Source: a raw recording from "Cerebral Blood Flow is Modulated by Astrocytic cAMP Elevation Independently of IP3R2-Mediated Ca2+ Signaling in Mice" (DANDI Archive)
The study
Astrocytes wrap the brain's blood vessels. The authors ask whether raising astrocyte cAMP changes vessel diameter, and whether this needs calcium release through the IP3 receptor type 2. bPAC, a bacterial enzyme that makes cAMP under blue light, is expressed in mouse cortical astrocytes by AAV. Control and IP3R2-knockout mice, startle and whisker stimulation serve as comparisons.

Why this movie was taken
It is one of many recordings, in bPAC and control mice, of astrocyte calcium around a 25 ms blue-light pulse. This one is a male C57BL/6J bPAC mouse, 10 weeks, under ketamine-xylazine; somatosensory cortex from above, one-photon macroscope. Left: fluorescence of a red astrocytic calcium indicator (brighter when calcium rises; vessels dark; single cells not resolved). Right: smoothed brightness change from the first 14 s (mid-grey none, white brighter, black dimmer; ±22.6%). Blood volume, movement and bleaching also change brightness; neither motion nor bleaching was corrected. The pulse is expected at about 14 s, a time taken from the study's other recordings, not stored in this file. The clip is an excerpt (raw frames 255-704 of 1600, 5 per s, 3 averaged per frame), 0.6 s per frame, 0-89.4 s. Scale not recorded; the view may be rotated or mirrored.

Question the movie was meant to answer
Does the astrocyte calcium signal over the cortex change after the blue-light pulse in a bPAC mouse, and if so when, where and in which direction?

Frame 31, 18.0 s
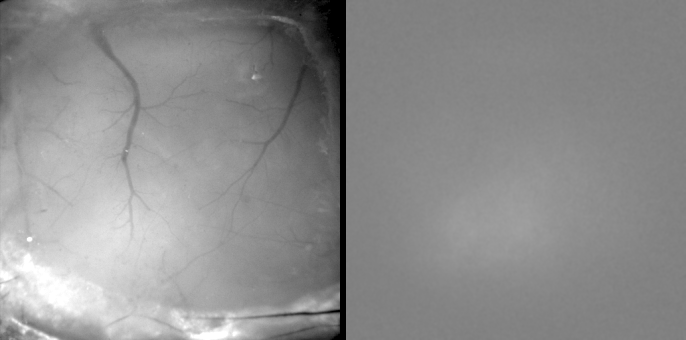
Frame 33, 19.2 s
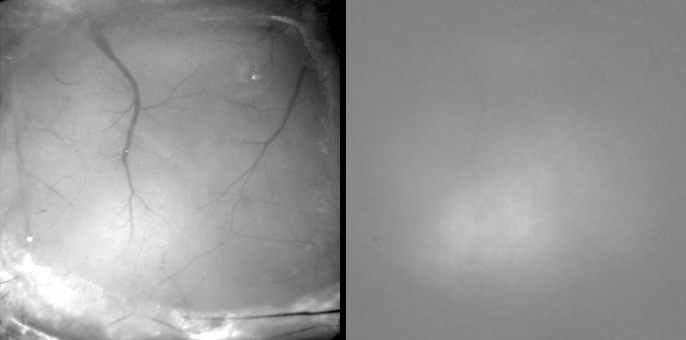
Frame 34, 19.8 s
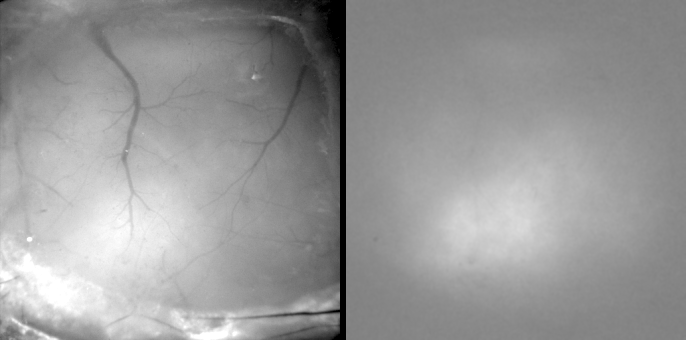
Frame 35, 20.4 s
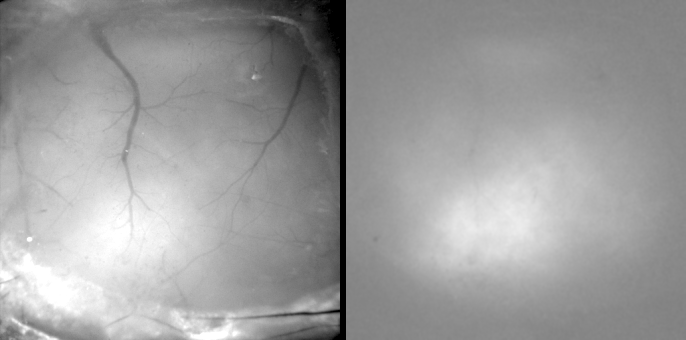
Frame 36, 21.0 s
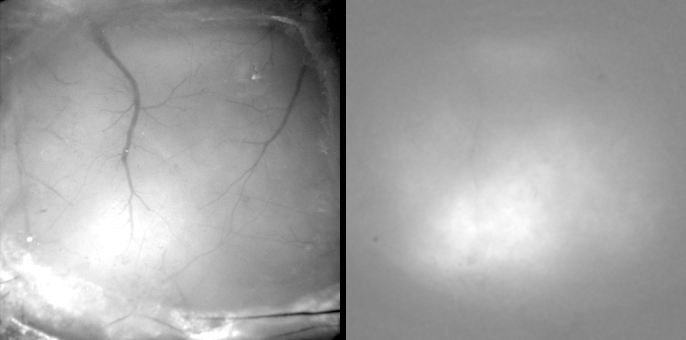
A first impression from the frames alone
Delayed, accelerating, single pooled calcium transient after the expected pulse. Seen: maps are flat to 15.6 s. A faint rise appears at 16.8 s, steepens from 18 to 20.4 s, slows by 22.2 s, peaks near 23-24 s and never repeats. Known: bPAC cAMP outlasts a brief flash in neurons. Inference: astrocytes integrate cAMP to a threshold, then release calcium regeneratively and end the release by themselves (store depletion or IP3-receptor inactivation) while cAMP may still be high. A transmitter or noradrenaline loop recruited by bPAC is an alternative. The pulse time is not stored, so the lag of 2-3 s is provisional.

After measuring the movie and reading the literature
Astrocyte calcium responses differ in size and pace
In four of four recordings from mice with a light-driven cAMP enzyme in astrocytes, and in neither of two controls, calcium-indicator brightness rose once, about 2-3 s after the expected flash and with gathering speed; larger rises were usually faster (5 of 6 pairs), so a simple fixed-size, all-or-none release fits poorly, but the cause is untested.

What could not be tested comes first. The pulse is not logged, light dose was not varied knowingly, cAMP was not imaged, and no knockout, blocker or single-cell view was available. Cause and mechanism are inference.

The observation stands. The brightest tenth of the field leaves baseline at 16.8 s, reaches half height at 19.8 s and peaks at +21.9% at 24.0 s; its slope grows until about 19.5 s. Clipping hides the top of the core, but unclipped cortex shows the same course. No motion was found, and no second event up to 89.4 s, the end of the excerpt. The event occurs in four of four bPAC recordings and neither of two controls, so light artefact or blood volume is unlikely to be its source. Three-frame averaging limits onset to about 0.6 s but cannot make a seven-second rise.

The threshold interpretation is only partly supported. Acceleration needs no threshold: a smooth chain of slow steps from the assumed 14 s pulse fits all four rises to 0.4-0.7% of peak, and fractional growth falls from the first measurable points. Step number and start time trade off, so this shows sufficiency only.

Two recordings share a mouse and a window, and allow a fairer test. In the same unclipped blocks, the response here is 0.37-0.45 of the other in size, and lags it by 0.5-0.7 s early in the rise and 1.3-1.5 s near the top. A 1.21-fold stretch about 14 s reproduces it to 0.8% of peak; a shift leaves 3.4%. Adding back the later dimming leaves a lag of 1.0-1.1 s at half height. Fixed-size release predicts similar size; strict proportionality predicts no lag. In this pair neither simple form holds. All-or-none cells recruited at different times could still produce it once pooled.

Across four recordings the larger response is earlier in five of six pairs; files 13 and 26 are the exception. Stretch fits better than shift in six of six, narrowly in that same pair. Against this reading: the two same-mouse recordings cross 3 SD in the same frame, and at matched size in different blocks their lag is mostly a shift, so pulse-time error may contribute. Timing also depends on size within recordings, so a recording-wide pace is not established.

How the event ends is unresolved, because lasting dimming overlaps the fall.

The source paper could not be opened; its title suggests the average transient is reported. The nearest opened work is ChR2 stimulation of astrocytes in slices, where latency and size also vary; cAMP sensitisation of IP3 receptors is established. What may be new is joint change of size and pace after brief cAMP drive in vivo, on one same-mouse pair.

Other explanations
(1) Threshold plus regenerative, self-ending release (about 20%). Its simple prediction, lag varies while size is similar, fails in the one same-mouse pair (size 0.37-0.45). For it: lag does vary, strict size scaling without lag change also fails, and pooled all-or-none cells recruited at different times could look graded and smooth. cAMP sensitising IP3 receptors through on-off junctions is published (PMC5471599). Store depletion or inactivation: untested.
(2) Recruited transmitter or noradrenaline loop, or brain state (about 12%). For: blocks of matched size in different recordings differ by up to 1.9 s at half-rise. Against: within the main movie a twofold size range already gives 0.5 s, and size and timing correlate in all 4 bPAC movies (rank r -0.57 to -0.82 for 10% and 50% times). So a recording-wide pace is not established. Scatter affects both measures.
(3) Pulse-time jitter. A shift alone fits worse in 6 of 6 pairs, but for 13 against 26 it nearly suffices, and at matched size (different blocks) the same-mouse lag is mostly shift: 0.46, 0.57 and 0.72 s at 10, 50 and 90%. It may contribute.
(4) Artefact or blood volume as source of the rise: below 5%; 0 of 2 controls rise, no motion. Blood volume may shape the fall: dimming of about 5-13% follows in 4 of 4 bPAC movies, spatially tied to the peak (r -0.94 to -0.98). Controls also dim slowly, so bleaching contributes. Decay cannot be read as calcium alone.
(5) Different light power, expression, anaesthesia depth or run-down with repeats: not recorded, can underlie the differences in drive.

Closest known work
Nearest opened: PMC12440239 (passages): ChR2 in astrocytes in slices; calcium rise latency and peak vary with light duty cycle and repeat number. Same: size and rise time of an optogenetic astrocyte response both vary. Differs: cation channel, 20 s or longer light, slices, no cAMP.
PMC5471599 (passages): review; cAMP potentiates IP3-evoked calcium release, including through IP3R2. Same: a route from cAMP to calcium. Differs: not astrocytes in vivo, no time course.
PMC12554215 (passages): red-light cyclase DdPAC in cortical astrocytes; potentiation persists without IP3R2, haemodynamics rise. Differs: no such calcium transient in the passages read.
PMC6981284 (passages): astrocyte calcium (peak 7.0 s after foot shock) and slower cAMP (41.9 s) in cortex. Differs: cAMP is not the trigger.
PMC10487464 (passages): brief blue light on a Gq opto-receptor in astrocytes; large calcium rises. Differs: Gq.
PMC13355343 (passages): olfactory-bulb astrocytes; cites calcium via alpha-1 and alpha-2 but not beta receptors, which speaks against cAMP alone as trigger.
Left as new, at most: after a brief bPAC pulse, size and pace change together in vivo (1 same-mouse pair, 4 recordings).

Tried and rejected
My first draft said weaker responses 'start later'. Narrowed: 1 of 6 pairs goes against it, and the same-mouse pair shares a 3-SD onset.
My first draft said timing hardly depends on size within a recording. Withdrawn: 0.5 s for a twofold range in the main movie, rank r -0.57 to -0.82 in 4 of 4.
Travelling wave: 10% times differ by about 0.7 s over the field and follow amplitude; not needed beyond graded response plus scatter.
Simple exponential (regenerative) growth: log-increments fall in 4 of 4 movies; weak test at 0.6 s and on pooled cells.
Inferring the pulse time from convergence of rise times: 13.2-14.3 s depending on level and model-dependent; compatible with 14 s, not a measurement of it.
One-frame pulse artefact at 12-16 s: none reliable.
The first script stopped on file 142 because that control never rises; handled in a check.

